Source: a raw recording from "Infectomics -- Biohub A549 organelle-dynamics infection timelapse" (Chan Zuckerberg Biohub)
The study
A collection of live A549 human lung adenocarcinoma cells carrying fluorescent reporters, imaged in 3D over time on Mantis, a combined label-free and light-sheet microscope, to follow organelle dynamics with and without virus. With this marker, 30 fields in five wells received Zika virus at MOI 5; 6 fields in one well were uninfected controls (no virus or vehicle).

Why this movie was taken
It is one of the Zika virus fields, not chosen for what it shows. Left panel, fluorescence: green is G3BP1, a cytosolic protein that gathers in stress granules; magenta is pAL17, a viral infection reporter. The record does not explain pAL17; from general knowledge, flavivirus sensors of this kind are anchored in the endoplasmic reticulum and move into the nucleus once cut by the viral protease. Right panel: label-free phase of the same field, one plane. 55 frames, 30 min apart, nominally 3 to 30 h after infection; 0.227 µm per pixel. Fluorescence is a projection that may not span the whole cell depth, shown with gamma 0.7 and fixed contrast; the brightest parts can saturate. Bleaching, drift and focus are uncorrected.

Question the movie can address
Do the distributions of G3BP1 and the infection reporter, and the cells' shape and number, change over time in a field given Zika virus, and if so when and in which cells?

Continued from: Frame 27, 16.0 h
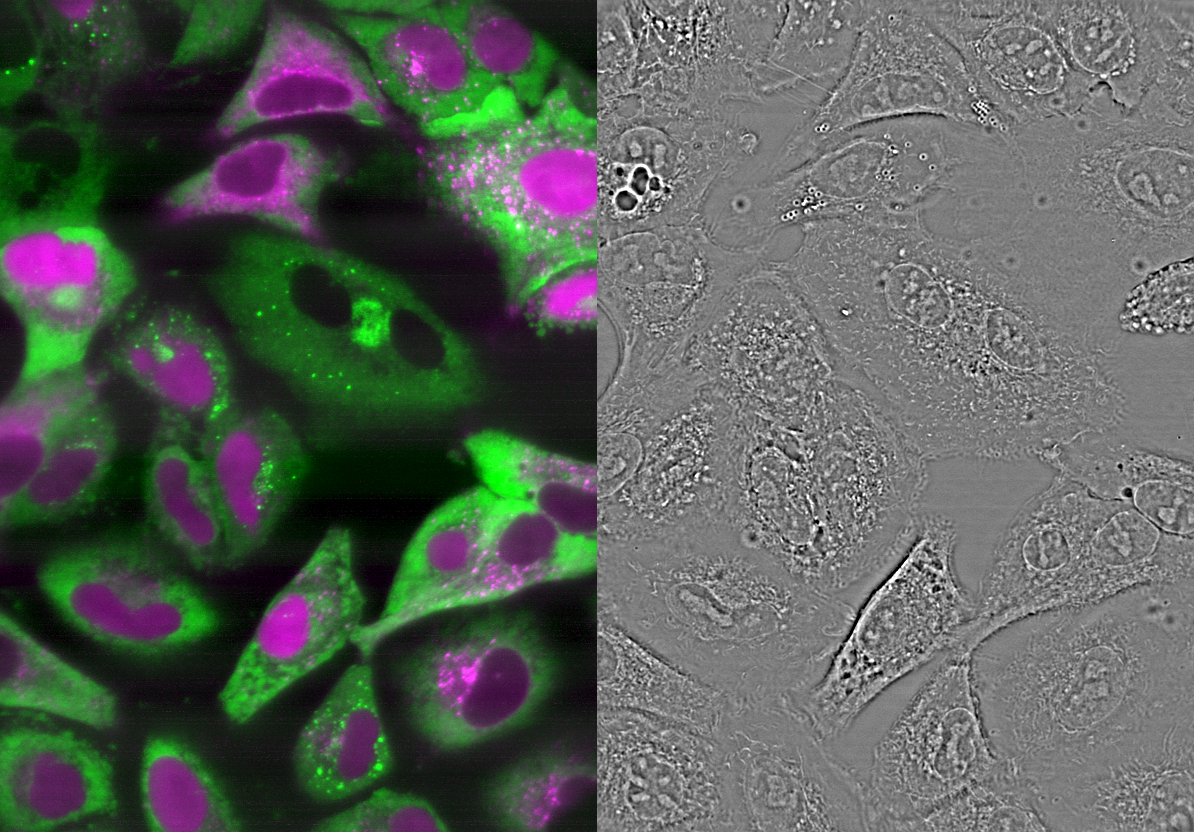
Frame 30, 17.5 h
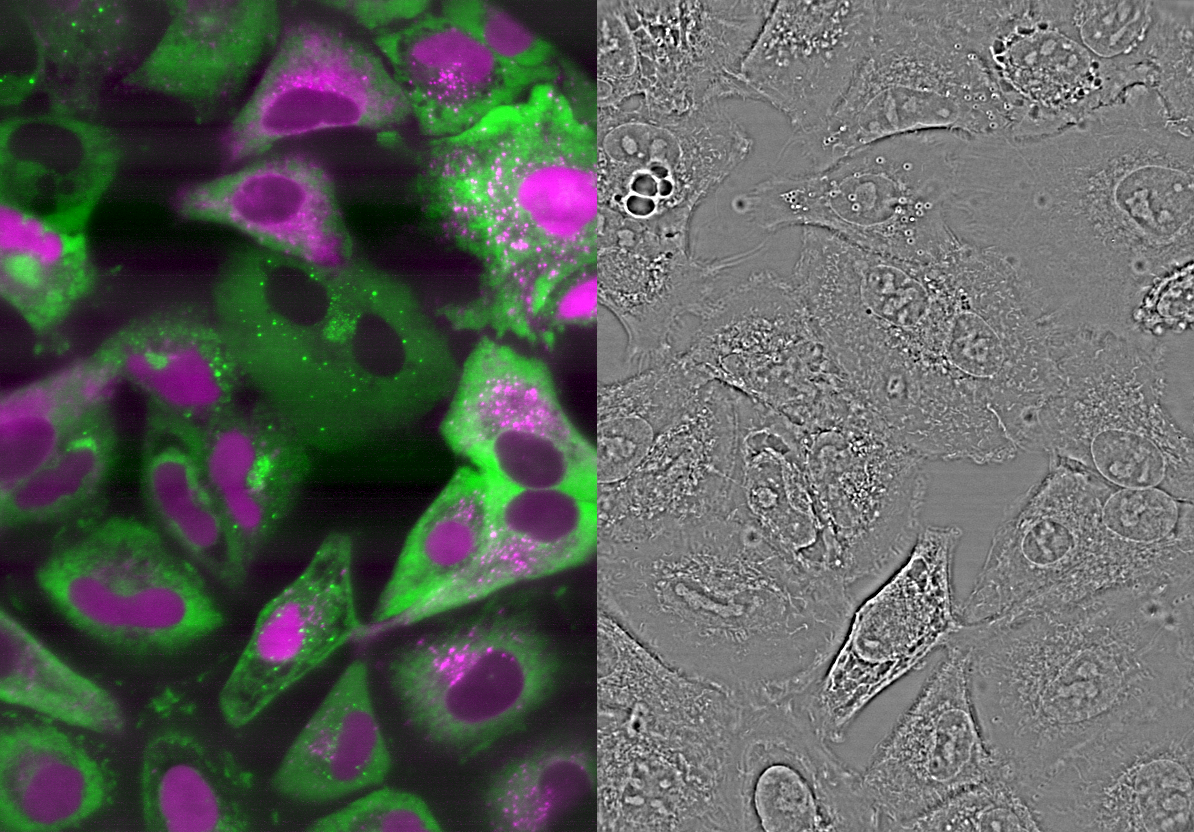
The stress granules prove short-lived in some cells while others begin the response. The lower cell that held large granules at 16.0 h has lost the large ones by 16.5 h, and only a few small foci remain in a refilled cytosol at 17.5 h, so most of its G3BP1 has returned to solution, probably as translation recovers or viral factors oppose assembly. Its pAL17 stays nuclear, so the granules clear without any sign that infection has been cleared. The vacuolated tapered cell goes the other way: foci appear at its edges by 16.5 h and spread through a dimmer cytosol. Its nuclear pAL17 had climbed for six hours beforehand, to more than 6 times the surrounding cytoplasm, the clearest case of protease signal preceding granules.

In the binucleate cell the dense patch collapses between 16.5 and 17.0 h into a faint cluster of fine dots, while the scattered foci persist. G3BP1 at the patch is therefore exchangeable and separate from the granules; if this is a replication site, its membranes may outlast the G3BP1. In one of the first granule-bearing cells, a patch instead tightens beside the indented nucleus.

At the bottom, one cell's cytosol becomes mottled around a sharply outlined, pAL17-rich nucleus by 17.0 h, possibly early injury or rounding. A neighbour still migrates into the gap.

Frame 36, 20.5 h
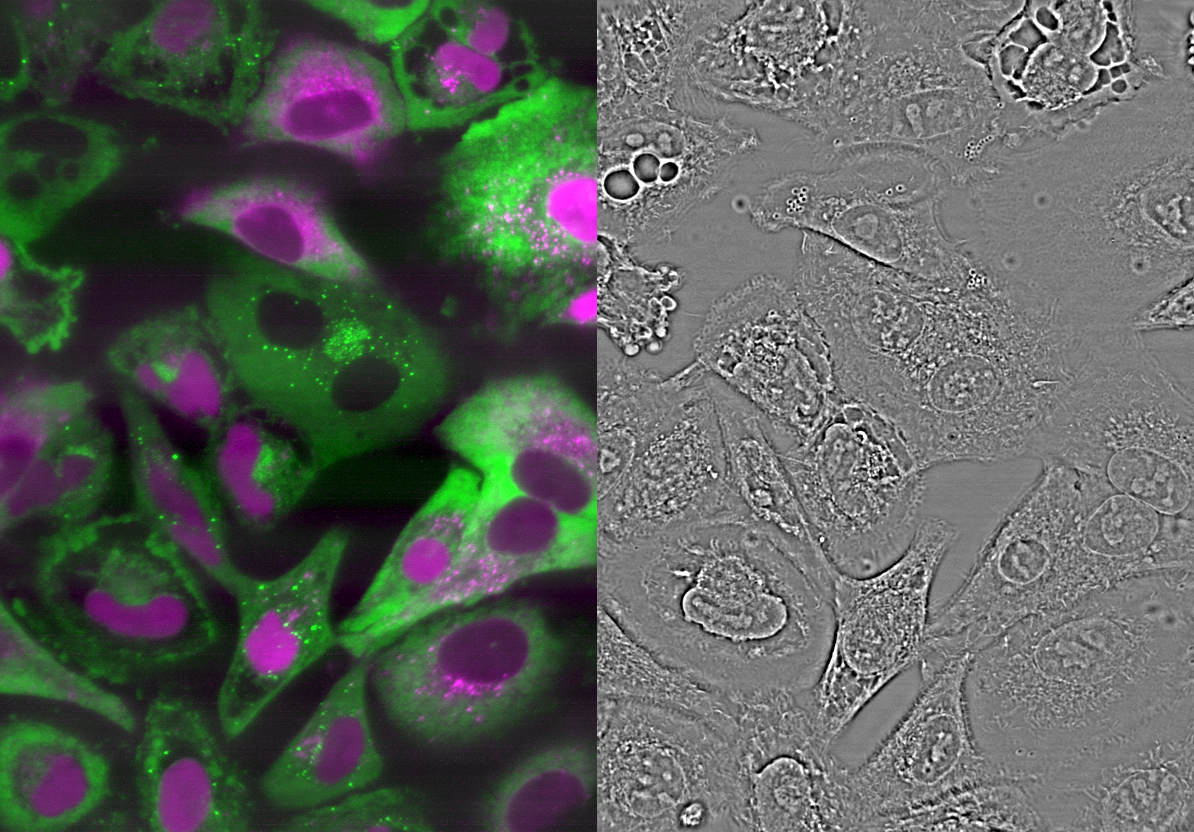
The stress response reaches further cells, hours after their reporter has moved, and vacuolation joins it. The kidney-nucleus cell, with smooth G3BP1 at 17.5 h and nuclear pAL17 already over 2.5 times its cytoplasm, forms large granules by 18.5 h and loses most of them over the next hour. By 20.0 h G3BP1-excluding holes surround its nucleus, and hazy G3BP1 then lies in the nuclear concavity. The lower cell that cleared its large granules earlier is a different cell, and carries only small foci, slightly more numerous from 18.5 h, a weak hint of a second round. The mottled bottom cell forms granules at 18.5 to 19.0 h and stays attached, so it was not simply dying.

The binucleate cell rebuilds its patch from about 18.5 h while its granules persist, strengthening the case that the two are separate pools.

Vacuoles enlarge in an upper cell and appear in its neighbour by 19.5 h. Zika can swell ER into such vacuoles (PMC6971992), but their origin here is unproven. The tapered cell's vacuoles largely recede. A left-edge cell contracts and blebs by 20.5 h, its fate unclear. Cells that keep smooth G3BP1 near the top and lower right also keep pAL17 around dark nuclei, so the two markers divide the field in the same way.

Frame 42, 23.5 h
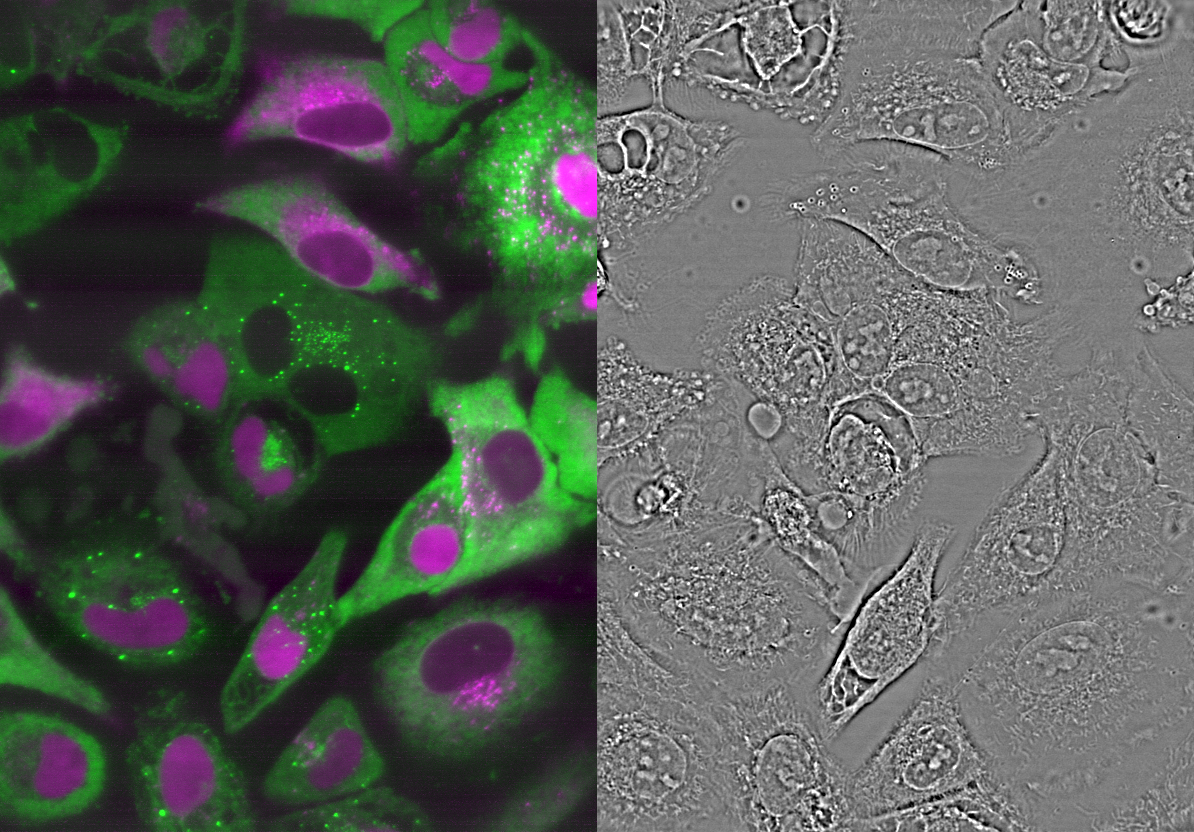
Cell death has begun, and it looks lytic. Near the left edge, a cell with a G3BP1 patch beside its nucleus contracts sharply at 21.0 h, and by 21.5 h only dim blebs remain. The thin spindle cell, probably its sister, carried scattered G3BP1 foci; it dims at 22.5 h and is a beaded ghost by 23.0 h, its cytosolic G3BP1 and nuclear pAL17 both nearly gone. Losing both pools within about an hour suggests membrane rupture, as in pyroptosis or secondary necrosis, and the clear balloons beside the remains fit this. In both cells pAL17 had become mainly nuclear, about 2 and 4 times the surrounding cytoplasm, so viral protease activity probably preceded death.

The kidney-nucleus cell now shows that the response can cycle. Nearly free of discrete granules at 20.5 h, it has many by 21.0 h, a second round in the same cell, and its G3BP1-excluding holes close. Alternation fits a stress kinase opposed by GADD34, which with PP1 dephosphorylates eIF2α (PMC3509664).

Stress and vacuolation alone do not predict death. The upper vacuolated cell largely recovers, while its upper-left neighbour swells until G3BP1 is confined to thin strands. The binucleate cell's patch loosens into dots while its granules persist. The blebbing left-edge cell's fate remains unresolved.

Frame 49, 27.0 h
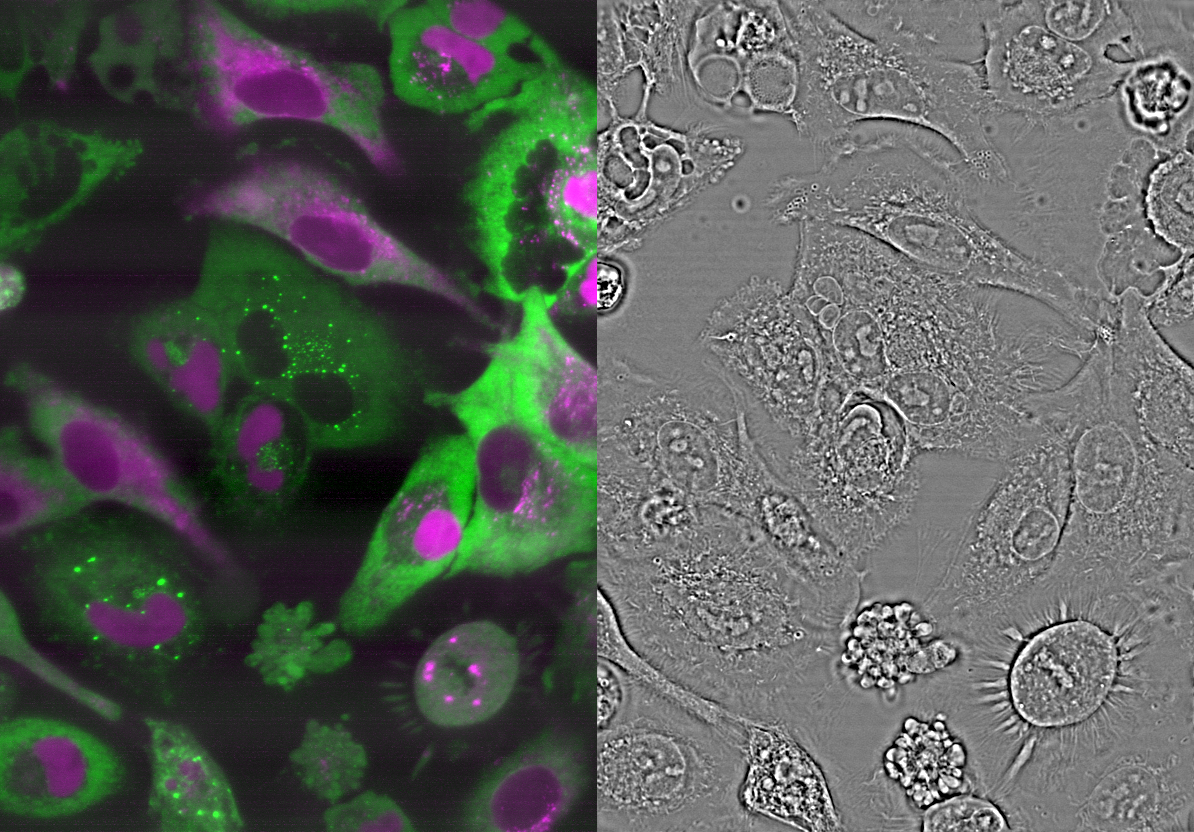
Cell collapse is now the main event, and it strikes cells whose reporter had long been nuclear. The tapered cell, still spread with granules at 26.5 h and with nuclear pAL17 about 9 times its cytoplasm, is a cluster of tight blebs by 27.0 h; its triangular neighbour, with a few small foci and a patch beside its nucleus, has already done this by 26.5 h. Both lose distinct nuclear pAL17 and granules but keep dim G3BP1 inside the blebs, so these look more like apoptosis than the earlier rapid lysis. The mottled bottom cell turns into a honeycomb of vacuoles at 25.5 h and blebs by 26.0 h, yet the granule-bearing cell in its place at 27.0 h is less blebbed, so its fate is open.

Vacuolation reaches the bright cell at the right edge: G3BP1-excluding compartments form from 24.0 h and ring its pAL17-rich nucleus by 24.5 h without granules, perhaps swollen ER. The upper-left cell contracts around balloon-like vacuoles. Its formerly vacuolated upper neighbour instead stays spread and nearly vacuole-free, so that recovery holds.

Meanwhile the large granule-free cell enters mitosis: it rounds on retraction fibres, its pAL17 patch breaks into large puncta, and G3BP1 enters the former nuclear space. Its nucleus was never clearly brighter than its cytoplasm for pAL17, so it probably has little or no productive infection.

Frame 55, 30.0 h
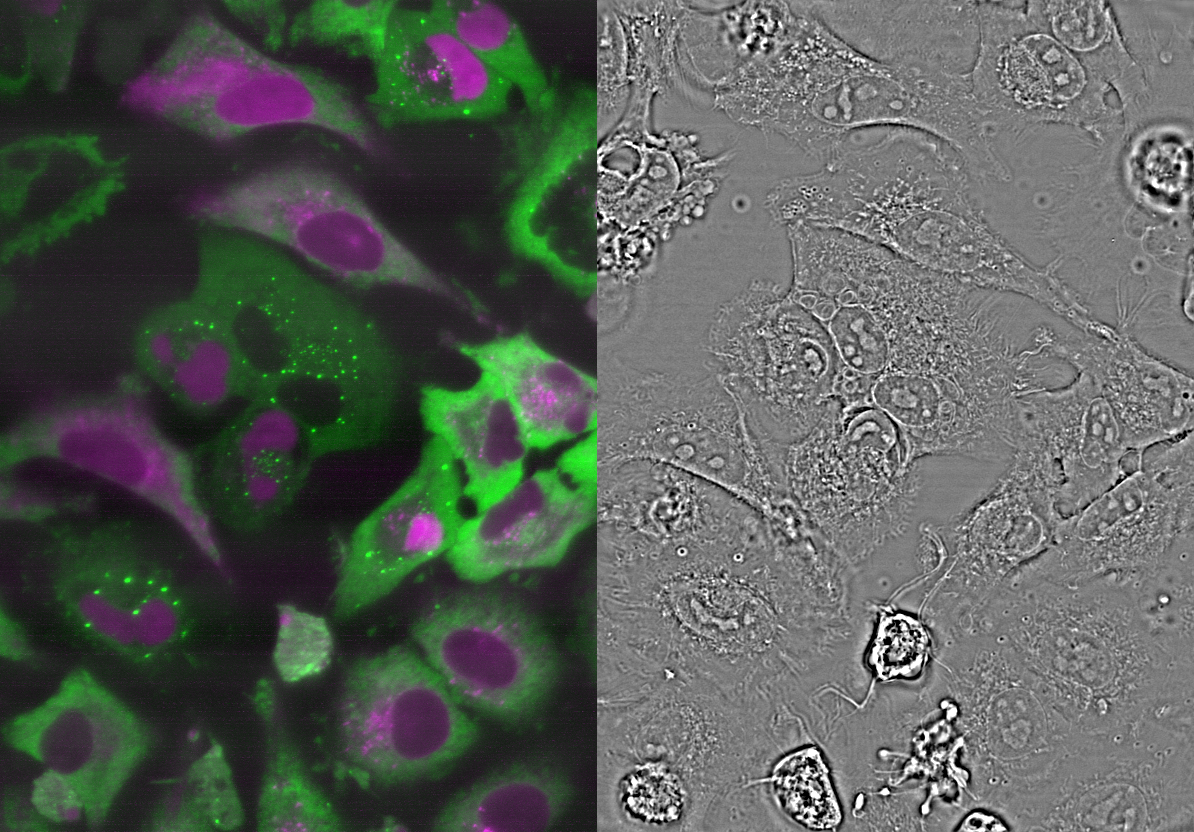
The field ends split between dying and proliferating cells. The mottled bottom cell loses most of its granules and shrinks to a compact body after 27.5 h. The triangular and tapered cells stay collapsed: the first fades and draws out into beaded strands, consistent with apoptosis followed by membrane rupture, while the second compacts with pAL17-rich bodies pinched off beside it from 27.5 h, probably pieces of its nucleus, which favours apoptosis. A bottom-left cell with pAL17 mainly in its nucleus, smooth at 27.0 h, blebs by 27.5 h and is shrunken by 28.0 h, so visible granules just beforehand are not required for death.

The mitotic cell has two daughters by 27.5 h that spread with diffuse G3BP1, and a bright right-hand cell rounds at 28.5 h and divides by 29.0 h. Both lineages keep dark nuclei and juxtanuclear pAL17, so they are probably uninfected or at an earlier stage.

Their neighbour forms granules only at 29.5 h. Its nuclear pAL17 had climbed from near parity with its cytoplasm at 13.0 h to more than 10 times by 29.0 h, so probable protease cleavage preceded the stress response by many hours. The binucleate and kidney-nucleus cells survive with granules, while G3BP1 fades from a nearby nuclear notch, reinforcing that patches are reversible.

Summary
G3BP1 is normally spread through the cytosol; when translation initiation stalls, it condenses with mRNA into stress granules. Until about 12.5 h these A549 cells mostly keep it diffuse while migrating and dividing. The infection reporter moves first: from about 10 to 13 h pAL17 leaves the cytoplasm and accumulates in the nuclei of some cells, as expected if viral protease cuts it free. The first widespread granules assemble in one such cell at 13.0 h, in its neighbour by 14.0 h, and in several more by 20.5 h. Some cells first gather G3BP1 beside an indented nucleus or, in the binucleate cell, between its nuclei. Granules dissolve in some cells and return in the kidney-nucleus cell, consistent with competition between a stress kinase such as PKR and its opponents. G3BP1-excluding vacuoles swell and sometimes recede, mainly after 16 h. Collapse begins around 21 h, with rapid cytosol loss in some cells and blebbing and shrinkage in others. Cells that keep dark nuclei go on dividing to 29 h, so the field ends mixed: infection probably advances at different speeds in different cells.

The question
Largely answered. G3BP1 clearly changes: diffuse at 3.0 and 11.0 h in most cells, in granules and patches at 14.5 and 20.5 h, and still granular in survivors at 30.0 h. pAL17 also changes, cell by cell. The nuclear-to-cytoplasmic ratio rises from about 1 at 9 h to 2 at 12 h and above 6 at 17 h in the tapered cell, and from about 0.7 at 9 h to 5 or 6 around 22 h in the kidney-nucleus cell. It stays near or below 1.3 in the large granule-free cell that divides. In three uninfected fields from one well, 90% of nuclei stay below a ratio of about 1.4 throughout, whereas here that limit is passed by 11 h and reaches about 4 by 17 h; a second Zika well behaves the same way. The uninfected fields grow towards confluence, with no comparable granules or wave of collapse in the frames examined. Virus is therefore the likely cause, with the limits that all controls share one well, started denser, and viral protein was not stained. Division and migration leave no simple fall in number.

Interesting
First, the reporter precedes the stress response by very different delays: an hour or two in the first granule-bearing cell, about six hours in the tapered cell, and more than twelve in a right-hand cell that forms granules only at 29.5 h. Protease activity alone therefore does not trigger granules; the amount of exposed double-stranded RNA or PKR may. I am confident of the order in these cells. A translation reporter with and without PKR would test the cause.

Second, the perinuclear G3BP1 patch behaves separately from granules: the binucleate cell's patch forms, loosens and rebuilds while foci persist. In A549 cells about 80% of Zika-infected cells cluster replication vesicles on one side of the nucleus by 24 h (PMC13288479), and G3BP1 binds Zika RNA (PMC6613768), so it may mark that site. I am confident of the behaviour, not the identity. Staining for double-stranded RNA and NS3, with photobleaching of G3BP1, would test it.

Third, neither granules nor vacuoles commit a cell to death. The binucleate cell survives to 30.0 h with granules while the tapered cell collapses, and an upper cell full of G3BP1-excluding vacuoles at 20.5 h is spread and nearly vacuole-free from 23.5 h to the end. The vacuoles could be swollen ER or endosomes; live markers for each plus a membrane-rupture dye would distinguish these.

